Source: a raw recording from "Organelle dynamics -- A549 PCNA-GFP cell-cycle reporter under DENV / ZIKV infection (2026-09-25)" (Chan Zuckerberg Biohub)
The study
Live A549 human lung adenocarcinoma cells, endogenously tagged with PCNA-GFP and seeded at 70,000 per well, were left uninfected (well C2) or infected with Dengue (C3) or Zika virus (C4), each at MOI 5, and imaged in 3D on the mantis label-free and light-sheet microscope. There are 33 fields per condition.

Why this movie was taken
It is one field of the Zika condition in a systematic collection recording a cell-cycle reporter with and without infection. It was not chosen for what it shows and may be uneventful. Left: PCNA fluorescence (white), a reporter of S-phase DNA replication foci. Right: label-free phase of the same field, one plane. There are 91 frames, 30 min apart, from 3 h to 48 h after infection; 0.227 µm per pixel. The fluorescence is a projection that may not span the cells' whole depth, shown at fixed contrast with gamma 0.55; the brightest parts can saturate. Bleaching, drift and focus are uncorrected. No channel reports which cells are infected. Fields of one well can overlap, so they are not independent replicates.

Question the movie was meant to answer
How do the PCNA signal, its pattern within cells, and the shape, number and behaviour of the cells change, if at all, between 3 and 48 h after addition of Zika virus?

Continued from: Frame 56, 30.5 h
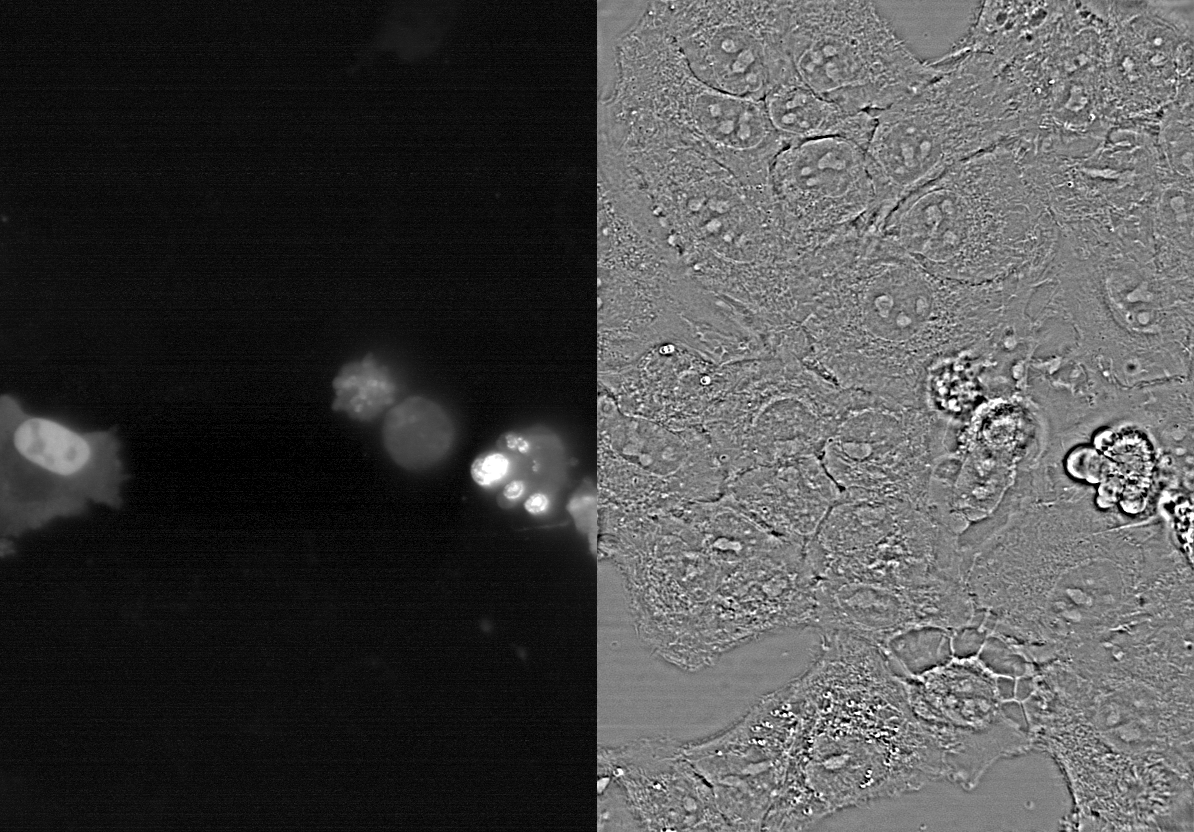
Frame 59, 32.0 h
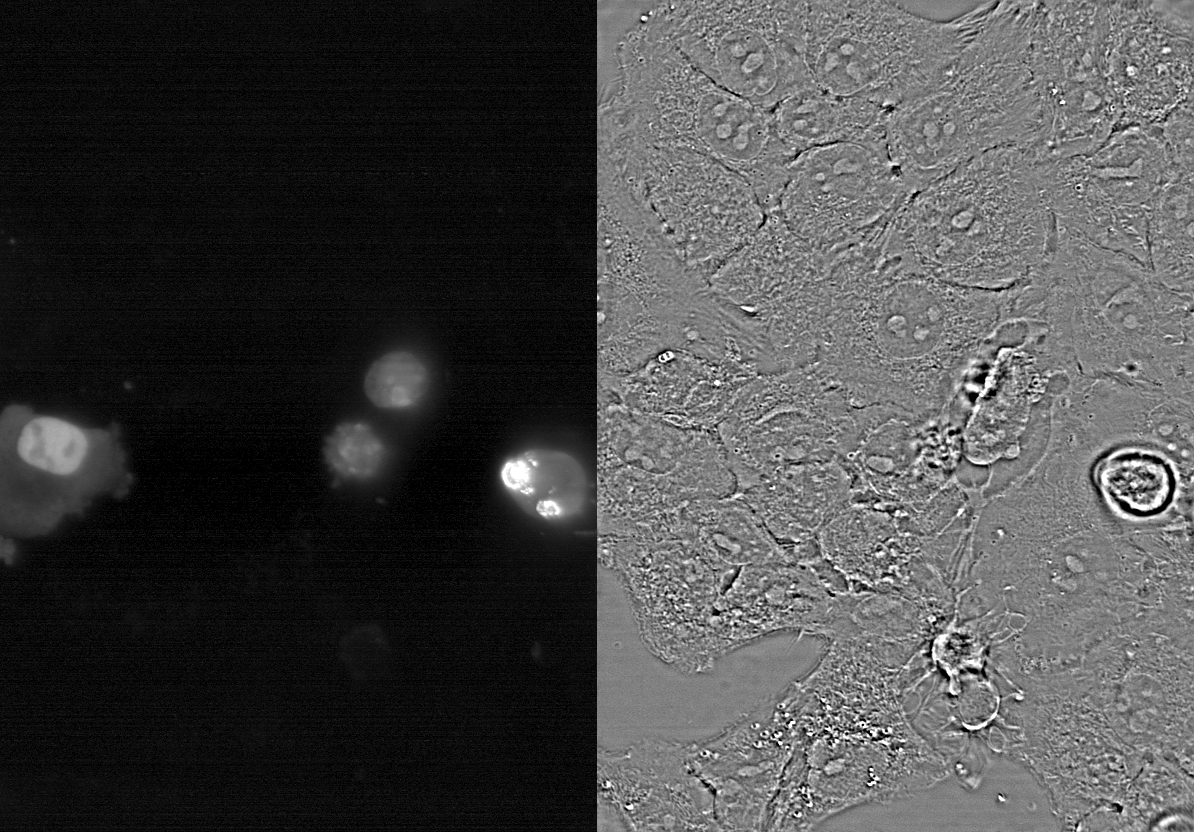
The field-edge cell passes into a later stage of death. Its lobes persist to 31.5 h, then merge into one smooth, round body by 32.0 h, while the intense PCNA clumps gather to one side. The apoptotic cell is probably losing cortical tension and swelling osmotically, an early step toward secondary necrosis, as its neighbour did earlier. Diffuse PCNA remains in the body, so full rupture is unlikely. The two dead or dying daughters swap places, probably carried by neighbouring cells.

The lower cell bridged by retraction fibres collapses at 31.0 h into a blebbed body with one large, clear bubble, and stays that way. Persistent collapse without daughters favours death over mitosis. It carries only faint fluorescence, so injury is not confined to bright PCNA-GFP cells, though the cause remains unknown.

An upper-island cell contracts sharply at 31.5 h and has respread by 32.0 h with a new internal border, suggesting division. The earlier sister's daughter keeps smooth PCNA about 16 h after dividing, consistent with a long G1.

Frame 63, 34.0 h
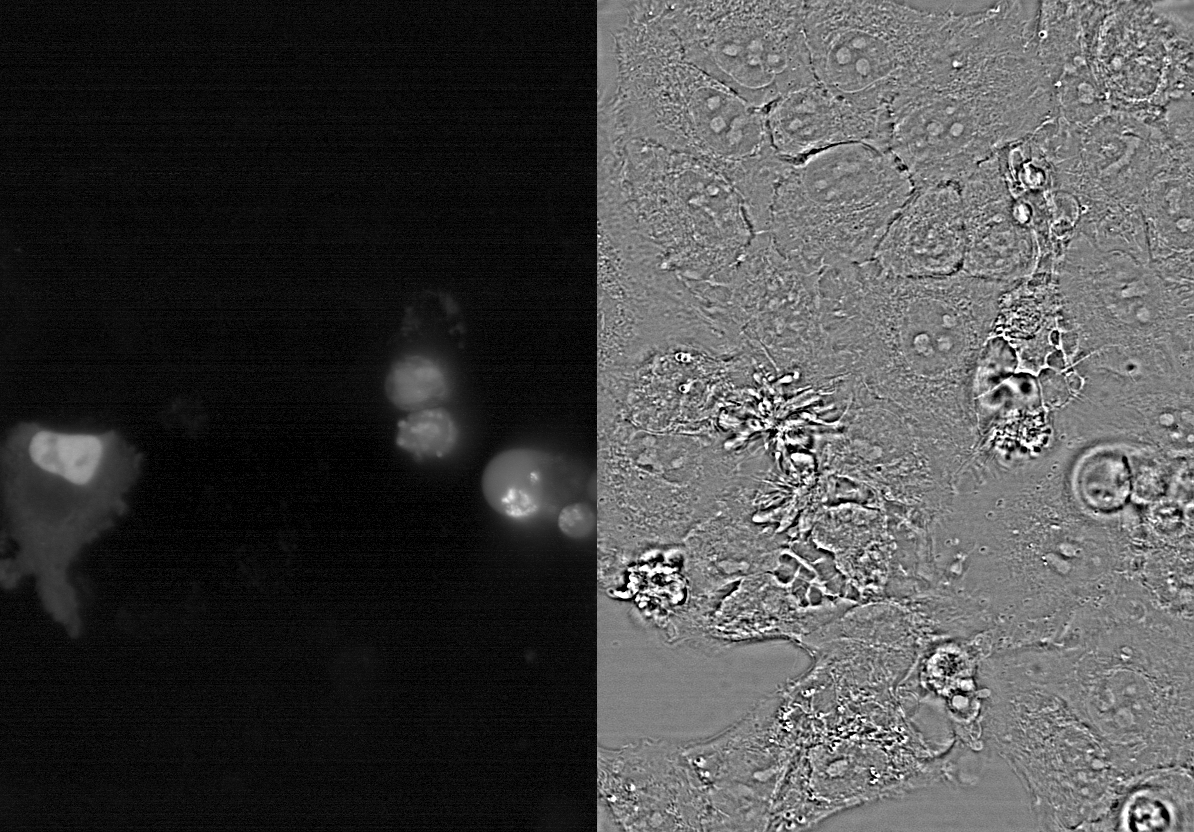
Death spreads into the untagged lower island between 33.0 and 34.0 h. A cell at its free margin, still spread at 33.0 h, collapses into a blebbed mass by 33.5 h and is a compact, lobed body by 34.0 h. Deeper in the island, at least one more cell pulls in by 34.0 h, leaving radiating finger-like protrusions. Such abrupt collapse suggests apoptosis, and its onset beyond 30 h would fit Zika cytopathology, but phototoxicity remains possible.

The upper-island cell contracts at 33.0 h and two smaller nucleated cells replace it by 33.5 h, so division continues. A neighbour retracts on fibres. Around the dead daughters, the adjacent cell develops clear pockets and faint fluorescence; vacuolation, gaps between retraction fibres or corpse uptake could explain this.

The dead field-edge cell loses refractility and one of its two intense PCNA clumps, probably through advancing secondary necrosis or fragmentation. The earlier sister's daughter keeps smooth PCNA and extends a long tail, so it remains motile and outside S phase.

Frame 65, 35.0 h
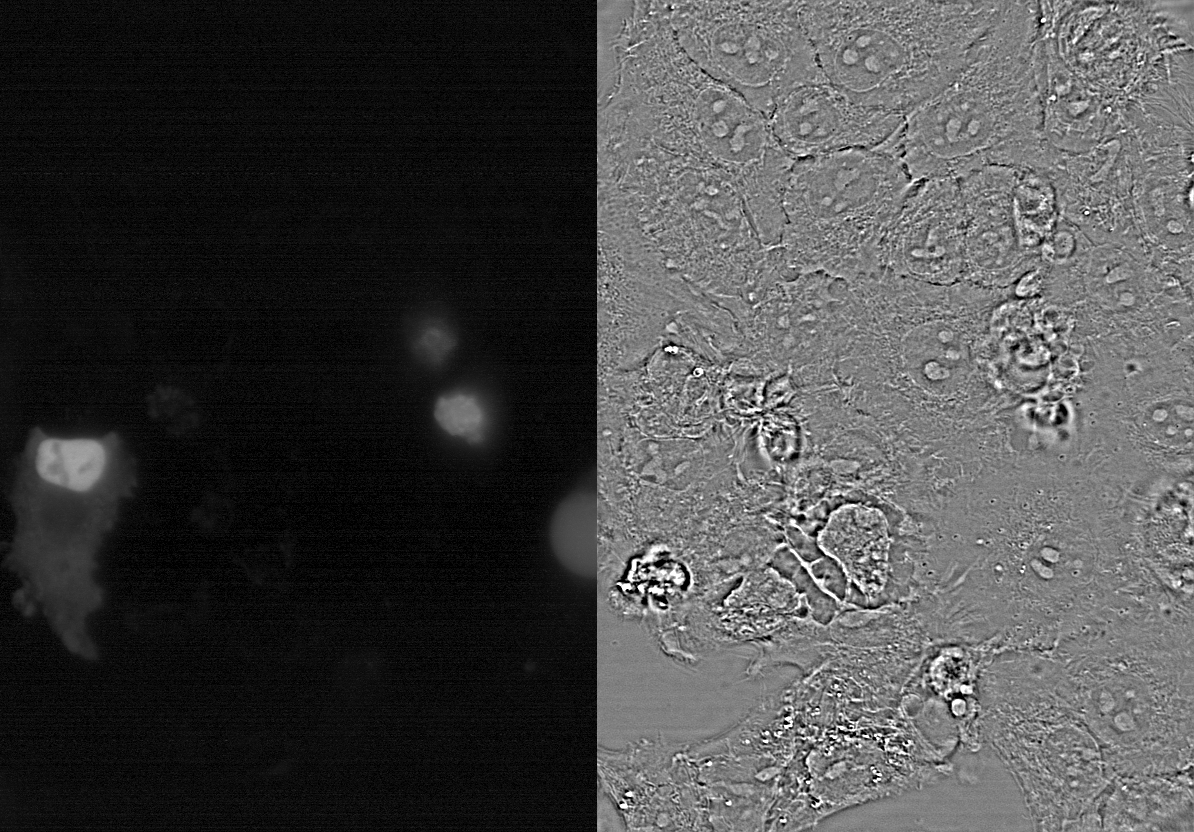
The swollen, PCNA-bright corpse of one late daughter probably loses membrane integrity. At 34.0 h it is still a smooth, round body, but by 34.5 h its outline is gone and most of its PCNA signal has faded, and only a weak remnant lasts to 35.0 h. Such a fast loss fits secondary necrosis, in which the membrane ruptures and soluble protein leaks out, though its movement out of focus could contribute. Its sister stays compact and retains PCNA. The pocketed cell around them contracts into a lumpy, granular mass, so it may now be dying too. The dead field-edge cell slips largely out of view as an enlarged body with diffuse PCNA.

In the lower island, the cell that threw out finger-like protrusions pulls most of them in and is reduced by 34.5-35.0 h to small compact bodies with weak fluorescence, while flat cytoplasm returns around them. That cell has probably died, with neighbours spreading over its place, although recovery of part of the cell cannot be excluded without a marker. Two granular neighbours below stay retracted, with strands bridging the gap between them. The free-margin cell remains collapsed. The earlier sister's daughter keeps smooth PCNA about 19 h after dividing.

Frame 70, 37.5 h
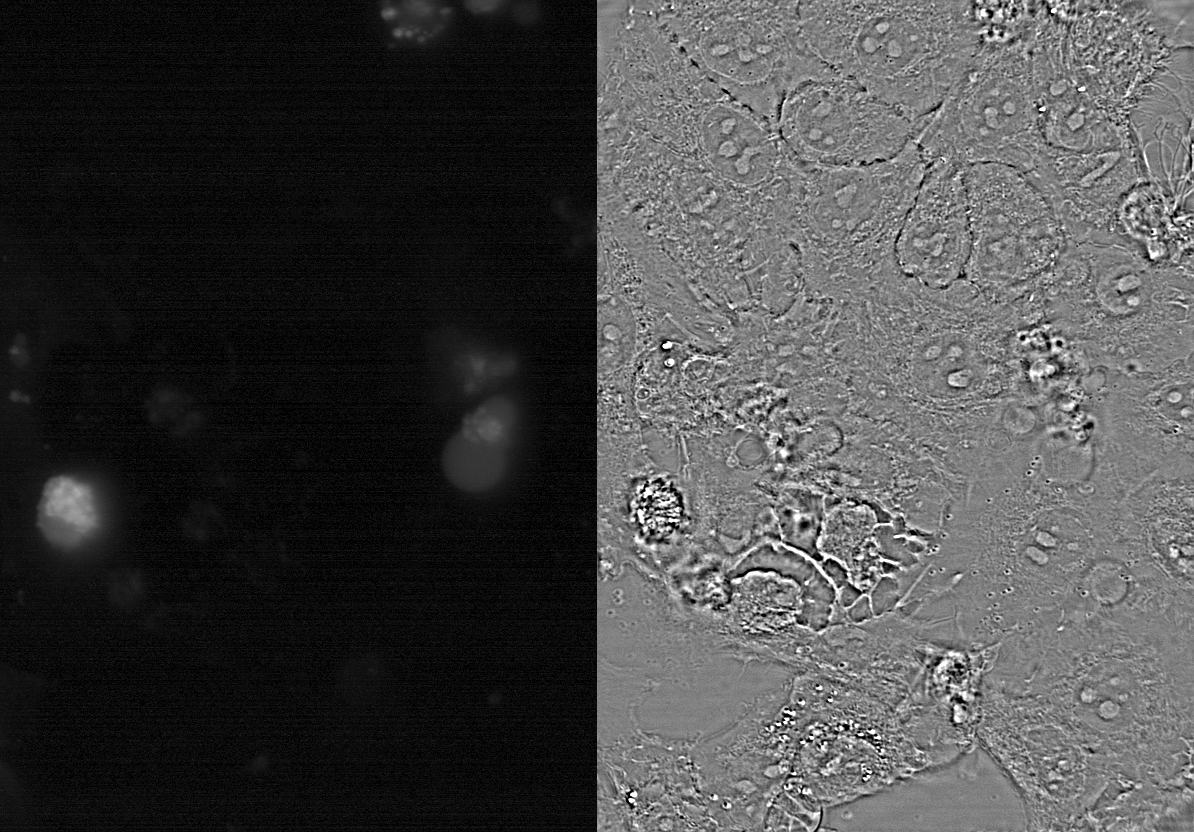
The last well-followed PCNA-GFP daughter dies, very probably by apoptosis, about 21.5 h after its birth and without any visible S phase. It narrows and its nucleus becomes smaller through 37.0 h, though PCNA stays smooth around clear nucleolar gaps. Within the next half hour it collapses into a compact, blebbed body with clumped PCNA. Mitosis would disperse PCNA evenly and should follow S phase, so it fits poorly. The long G1 could have been an arrest before death, from infection, phototoxicity or inherited stress.

The remaining late-daughter corpse turns from lobed to smooth by 36.0 h, then bulges into a large bubble of dim, diffuse PCNA, consistent with swelling toward secondary necrosis. The pocketed cell around it shrinks to granular debris, supporting death.

A cell at the upper island's flank retracts on long fibres at 36.5 h and is blebbed by 37.0 h; its fate is open. The retracted lower pair has not respread, yet most upper-island cells remain flat with clear nucleoli.

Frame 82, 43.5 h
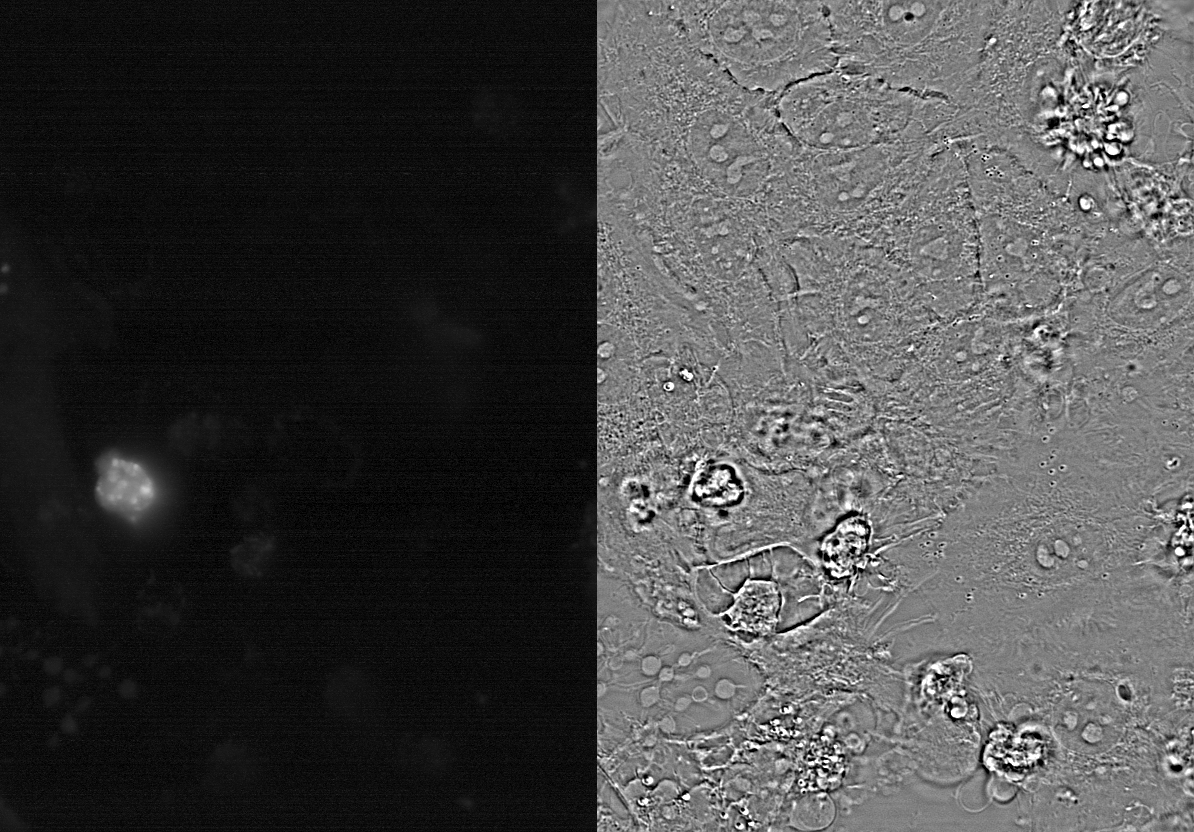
Cell death spreads among the lower cells and reaches the upper island's flank, while most of that island stays intact. The granule-rich lower cell contracts by 38.5 h into a dense, blebbed mass. A cell at the free margin collapses by 40.5 h and remains compact, with clear bubbles at its edge. One of the retracted pair becomes a lobed body by 41.5-42.5 h, and the other shrinks. A flank cell abruptly forms a cluster of lobes by 43.5 h. A PCNA-positive cell near the top edge is already broken into bright beads at 38.0-39.5 h, which suggests apoptosis.

A dim PCNA-positive cell spreads beside the granular mass at 39-40 h, then withdraws by 40.5 h and leaves long fibres on bare substrate. The fibres swell at 41.0 h and round up by 42-44 h into separate PCNA-containing bodies about 2-6 µm wide. Apoptotic A549 cells can leave such a footprint, which rounds into vesicles (PMC12528690), so this is probably a dying cell's residue, though its body is out of view and ordinary retraction is possible.

The last PCNA-GFP daughter stays condensed for 6 h, its PCNA sharpening into clumps. The late-daughter corpse has faded by 42.5 h, consistent with secondary necrosis. An upper-island cell contracts at 41.5 h, and two nucleated cells probably replace it by 42.5-43.5 h, so division continues.

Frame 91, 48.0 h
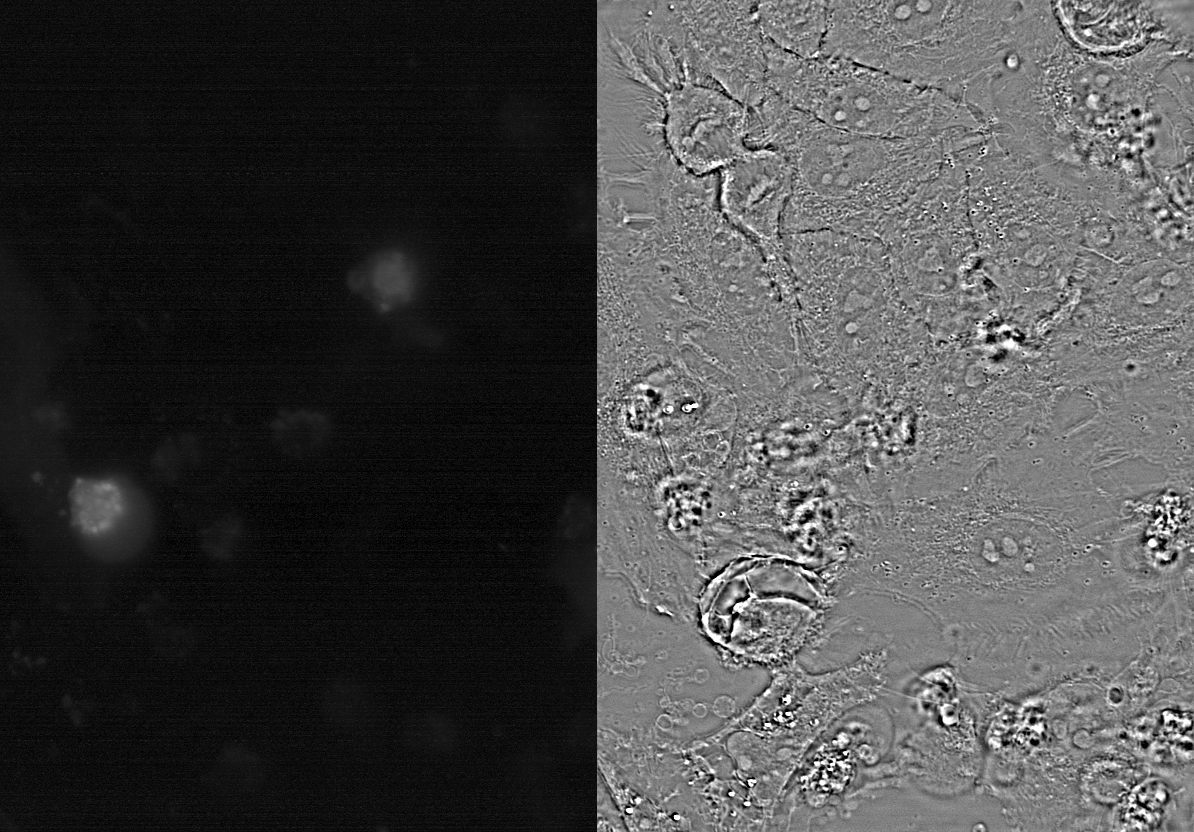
Death continues to 48 h, yet the upper island is still proliferating. One untagged cell is flat with clear nucleoli at 47.0 h, contracts at 47.5 h and at 48.0 h is two joined, rounded bodies with parallel bars, probably separated chromosomes in late mitosis. A second, at the top edge, is rounded with a plate-like bar at 47.5 h. Zika exposure has not stopped division everywhere.

The last PCNA-GFP daughter's corpse stays condensed through 45.0 h, then by 46.0 h bulges a rounded bubble of diffuse PCNA beside clumps that stay compact. This fits progression toward secondary necrosis, with the clumps probably held in nuclear remnants. A cell below the upper island collapses into a lobed body by 45.0 h and never respreads, so it is probably dying. The lobed flank cell loses refractility and becomes granular, supporting death. The round bodies left on the retraction fibres lose nearly all their PCNA between 44.5 and 45.0 h while their outlines remain, so their membranes have probably become leaky.

A new blurred PCNA-positive body is clear from 46.0 h, perhaps a drifting corpse. Late death without a uniform cell-cycle block fits Zika cytopathology. Three uninfected fields imaged the same way keep intact cell layers and S-phase nuclei late in the recording, so imaging alone is an unlikely cause, but infection status stays unmarked.

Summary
A549 cells copy their DNA with PCNA clamps, divide, migrate and eventually die in this Zika-exposed field. PCNA gathers into foci in S phase, becomes smooth in G1 and G2, and mixes through the cell when the nuclear envelope breaks down at mitosis. One tagged cell finished S phase by 7.5 h and divided by 9.5 h. A bright pair, probably sisters, replicated from at least 3 h to about 14-15 h, then divided at about 16 h and 18 h. Untagged cells divided repeatedly from 3 h to 48 h, and by 32 h cells covered most of the open substrate.

The later-dividing sister's daughters never spread properly and collapsed at 28 h. A field-edge cell entered S phase at 24 h, lost most of its replication foci at 28 h and died by 30.5 h. The earlier sister's daughter died at 37.5 h without a visible S phase. Untagged cells began to die from about 31 h, and one retracting cell left fibres that rounded into PCNA-containing bodies. By 48 h shrunken, granular bodies were scattered among the lower cells, while the upper island was largely intact and still dividing.

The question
The movie answers this partly. Early PCNA patterns follow a normal cycle: foci, then smooth G2 nuclei and complete divisions, with no G2 block in the cells followed. S-phase entry at 24 h also argues against a general G1/S block, but that cell lost its foci after about 4 h, whereas the bright pair replicated for at least 10.5 h. Cell cover rises to about 32 h, then collapse and granular bodies accumulate by 48 h. The remaining strong PCNA signal is then in corpses, so late cycling of tagged cells cannot be read from it. ER vacuolation was never clear.

Three uninfected C2 fields differ clearly: their cell layers stay intact, S-phase nuclei persist late and only a rare lobed cell is seen, while another Zika field also fills with rounded corpses. Imaging or the tag alone is therefore an unlikely cause of the death. A549 apoptosis by 48 h at high virus dose has been reported (cited in PMC7349056). Each condition is one well and infection is unmarked, so a viral cause is supported but not shown cell by cell.

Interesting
1. The late-dividing sister's daughters stayed round and blebbed for about 10 h, then collapsed almost together. Inherited mitotic damage or shared death-regulator levels could explain this. The pattern is clear but the cause is unknown, and it is one pair. Tracking many sister pairs with chromatin and caspase reporters, with and without Zika, would test it.

2. The field-edge cell's PCNA became nearly as smooth as in G1 about 4 h into S phase, 2 h before it collapsed. Replication may stop before death, perhaps through viral stress or DNA damage, though defocus could contribute. Confidence is moderate because it is one cell. Pulse labelling of new DNA with a damage marker, compared across C2 and C4 cells, would test it.

3. Death was patchy: lower cells died while the upper island kept dividing. Local viral spread, signals from dying neighbours or uneven cell resistance are possible. The pattern is fairly secure in this field, its cause is not. Viral envelope or double-stranded RNA staining at the endpoint, matched to each cell's history, would separate them.

